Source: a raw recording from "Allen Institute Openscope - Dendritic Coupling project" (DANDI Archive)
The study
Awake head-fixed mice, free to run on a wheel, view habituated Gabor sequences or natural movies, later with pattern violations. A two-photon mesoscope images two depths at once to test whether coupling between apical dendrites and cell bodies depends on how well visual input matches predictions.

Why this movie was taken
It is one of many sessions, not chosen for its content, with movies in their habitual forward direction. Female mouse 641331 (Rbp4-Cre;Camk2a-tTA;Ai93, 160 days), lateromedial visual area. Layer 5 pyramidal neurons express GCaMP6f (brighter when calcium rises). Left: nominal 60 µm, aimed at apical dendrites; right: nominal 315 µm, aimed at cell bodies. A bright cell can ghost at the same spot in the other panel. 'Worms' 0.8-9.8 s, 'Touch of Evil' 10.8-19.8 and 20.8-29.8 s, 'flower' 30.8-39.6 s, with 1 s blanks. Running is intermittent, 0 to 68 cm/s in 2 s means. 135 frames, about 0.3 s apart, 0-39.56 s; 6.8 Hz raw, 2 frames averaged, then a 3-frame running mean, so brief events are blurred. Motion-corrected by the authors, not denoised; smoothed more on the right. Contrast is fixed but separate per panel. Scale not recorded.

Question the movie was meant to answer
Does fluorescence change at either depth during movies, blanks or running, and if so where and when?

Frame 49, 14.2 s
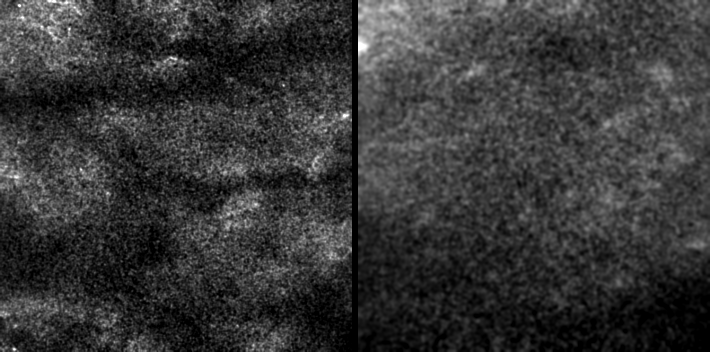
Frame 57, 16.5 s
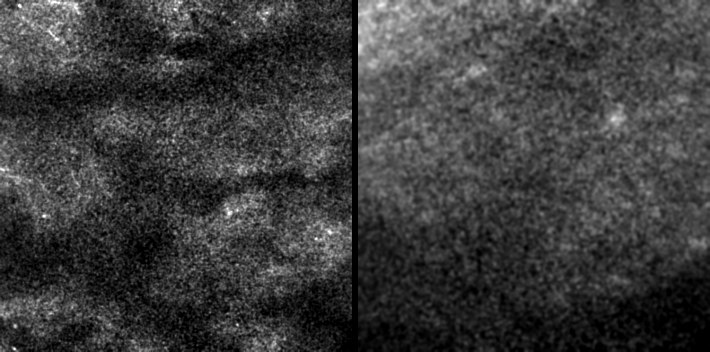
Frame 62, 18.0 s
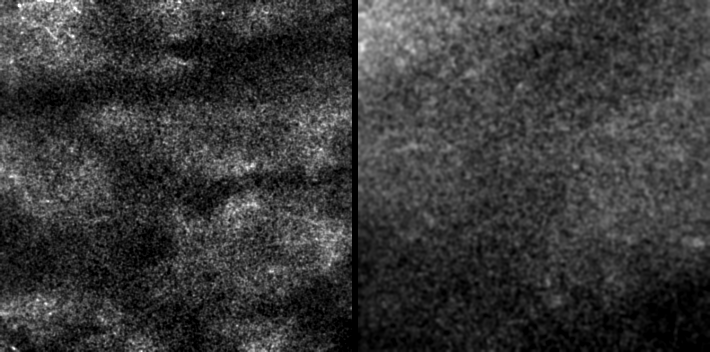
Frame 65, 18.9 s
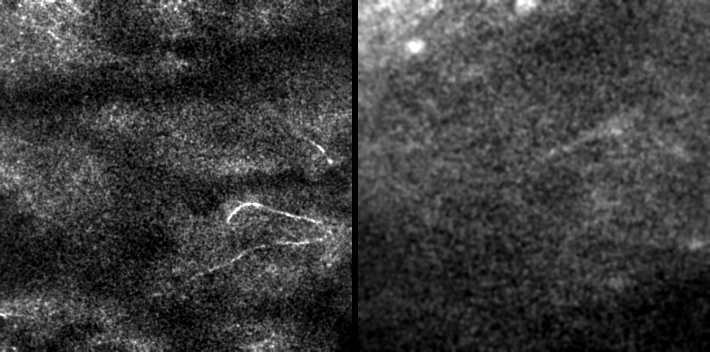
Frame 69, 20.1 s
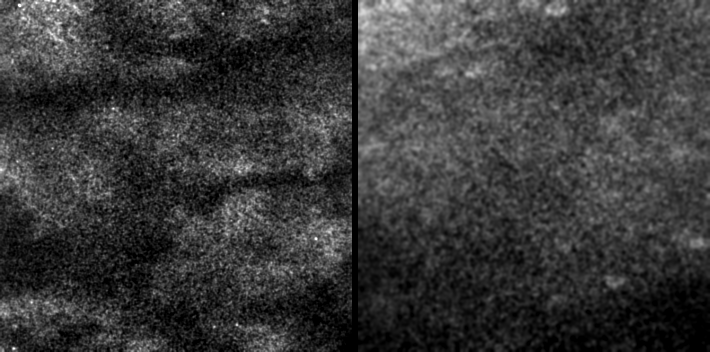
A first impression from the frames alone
The same few tuft segments light 3.4 s into both showings of 'Touch of Evil'. Seen: the segment beside the vessel and some right-edge segments brighten at 14.2-14.5 s and again at 24.2 s, both 3.4 s after clip onset. Running was about 0 cm/s the first time and about 15 cm/s the second. Inference: a repeated image feature may drive particular layer 5 dendrites with a precision of a few tenths of a second. Set size is not reproduced: a fork near the right edge and mid-field processes join only in the second showing, so the drive may be similar while recruitment of other branches varies. Two repeats cannot exclude chance.

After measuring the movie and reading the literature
Same dendrite pieces light when a clip repeats
Three small patches of nerve-cell dendrite in a mouse's visual cortex lit up only twice in 40 seconds, both times about 3.5 seconds into the same film clip; this is one coincidence that could be luck, but cells in two of three other recordings with a repeated clip also tended to fire again at the same film moment.

The mouse saw the same 9 s clip, Touch of Evil, twice in a row, and the first reader saw the same few pieces of apical dendrite light at the same moment of each. That is in the pixels. The first event is four compact spots in three places: beside the upper vessel, at the right edge, and at the end of the second vessel. All are bright again in the second event, and none of the three places crosses z 3 at any other time in 40 s. The lag is 9.8-10.0 s, the clip period; centroids fall 3.4-3.7 s after onset. Movement is 0.2 px or less, texture is unchanged, and no deeper cell is bright both times. Averaging blurs the timing by up to about a second but cannot place light at the same spots 10 s apart.

The inference is weaker, and the decisive test, all presentations in the session at raw rate with pupil and running, could not be run. Sites that fire together are probably one cell or group, so this is one repeated moment. I estimate about 15% for luck, allowing for post-hoc choice. A tuft-plane catalogue that first gave 2 of 2 matching sites fell to 0 of 0 or 1 of 1 under other settings, so it adds nothing. With this event removed, the opening of the clip shows no tuft-frame repeatability (z 0.7), and some different-clip pairs also scored high.

Other recordings supply the support. Merging co-active sites, mouse 660986, with recorded running zero, repeats 3 moments in tufts (6-7 of 7 sites) and 3 in the soma plane (9-10 of 13). The same mouse two days later repeats 3 in the soma plane (5 of 6), one at clip onset, and none is testable in the tuft. Shifted nulls average 0.5 moments or less. Against it, mouse 621603, the only other Touch of Evil pair, gives 0 of 1 in each plane, while its different-clip pairs coincide in 2 of 2 and 1 of 1 tuft sites. So locking appears in 2 of 3 other movies.

The fork and mid-field branch are silent the first time and strong the second. A second neuron joining is simplest; a focal shift with running or a partly active tuft remain open. Sibling branches of a layer 5 tuft usually fire together.

Sparse events fixed in movie time with variable gain are already described for this film in V1 layer 2/3 (PMC8397750). I found no print of it for LM layer 5 tufts (searches 17, 18, 25, 26, 28, 30, 31, 36, 37). What is left is a likely, ordinary extension resting here on one repeat.

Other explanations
1. Chance recurrence of a spontaneously active neuron: about 0.2. For: one repeat, post-hoc choice, other sites recur at unrelated lags, and different-clip coincidences do occur in 621603. Against: lag equals the clip period; same-clip excess in two other movies.
2. Running, arousal or clip-onset timing shared by the showings: about 0.07. For: running correlates at r 0.80 between showings; different clips at the same phase also score. Against: speed about 0 at A and rising at B (metadata); sites silent at this phase of the other two clips; locking seen in a mouse with recorded running 0. Pupil not available.
3. Motion, registration or crosstalk: about 0.02.
For the separate claim that recruitment varies:
(a) fork and mid-field branches belong to another neuron, about 0.6. For: silent at A while two of the shared sites were as bright or brighter at A; tuft siblings normally fire together.
(b) small focal shift changing which pieces are in plane, about 0.2. For: B-only pieces adjoin A pieces at all three places. Against: no texture change, an insensitive test.
(c) partial activation of one tuft, about 0.15. Needs cell tracing, which cannot be done from one plane.

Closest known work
Nearest: PMC8397750 (opened passages): Touch of Evil (30 s clip, 30 repeats), awake mouse V1 layer 2/3, GCaMP6s; sparse activity episodes precise in movie time, unstable in gain across weeks. Same: film, sparse time-locked events, variable strength. Left as new: only the setting, LM layer 5 tuft, and here on one repeated moment.
PMC10619982 (opened passages): V1 and AM-PM units 97% movie-tuned, also when immobile. Differs: spikes, no dendrites.
PMC6974354 (opened passages): V1 layer 5 tuft branches of one neuron fire together (r 0.92; 3% branch-specific), unaffected by visual stimulation or running. Makes partial-tuft recruitment unlikely a priori; gratings and darkness, not natural movies.
PMC10860604 (opened passages): tuft and somata with pattern violations; no natural-movie repeat found.
PMC7018721 (abstract only): natural images reliably represented by sparse, variable V1 populations.

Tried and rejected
Whole-field correlation of A and B (-0.007), dominated by noise. Strict catalogue (z>5) missed event A, so its 'no pairs' does not count. Clip-shift population similarity ranked first for the Touch of Evil pair in both planes but is confounded by matched running, and different-clip pairs also scored in some tuft settings. A similarity test on 621603 was insensitive. Tuft-plane site count of a check withdrawn as support because a check did not hold it steady. Catalogue thresholds differed between main (3.5) and other movies (4); a check applies both to all. First registration gave no output; the Fourier version aligned day 162 (soma plane offset 9,19 px) but not day 182. No site was active at 3.4 s on day 162. Soma x316 y98 fires at 22.1-22.4 and 24.5 s, not at 14.2 s, so is not the parent of the shared pieces.
Processing: motion correction, 2-frame averaging, a 3-frame running mean and one fixed contrast widen and blur timing but cannot create light at the same sites 10 s apart; temporal smearing spans about 1 s. The excerpt limits the test to two showings. Movies 621603 and 660986 were denoised by the authors, which can spread one signal over several sites; hence the merging into moments.

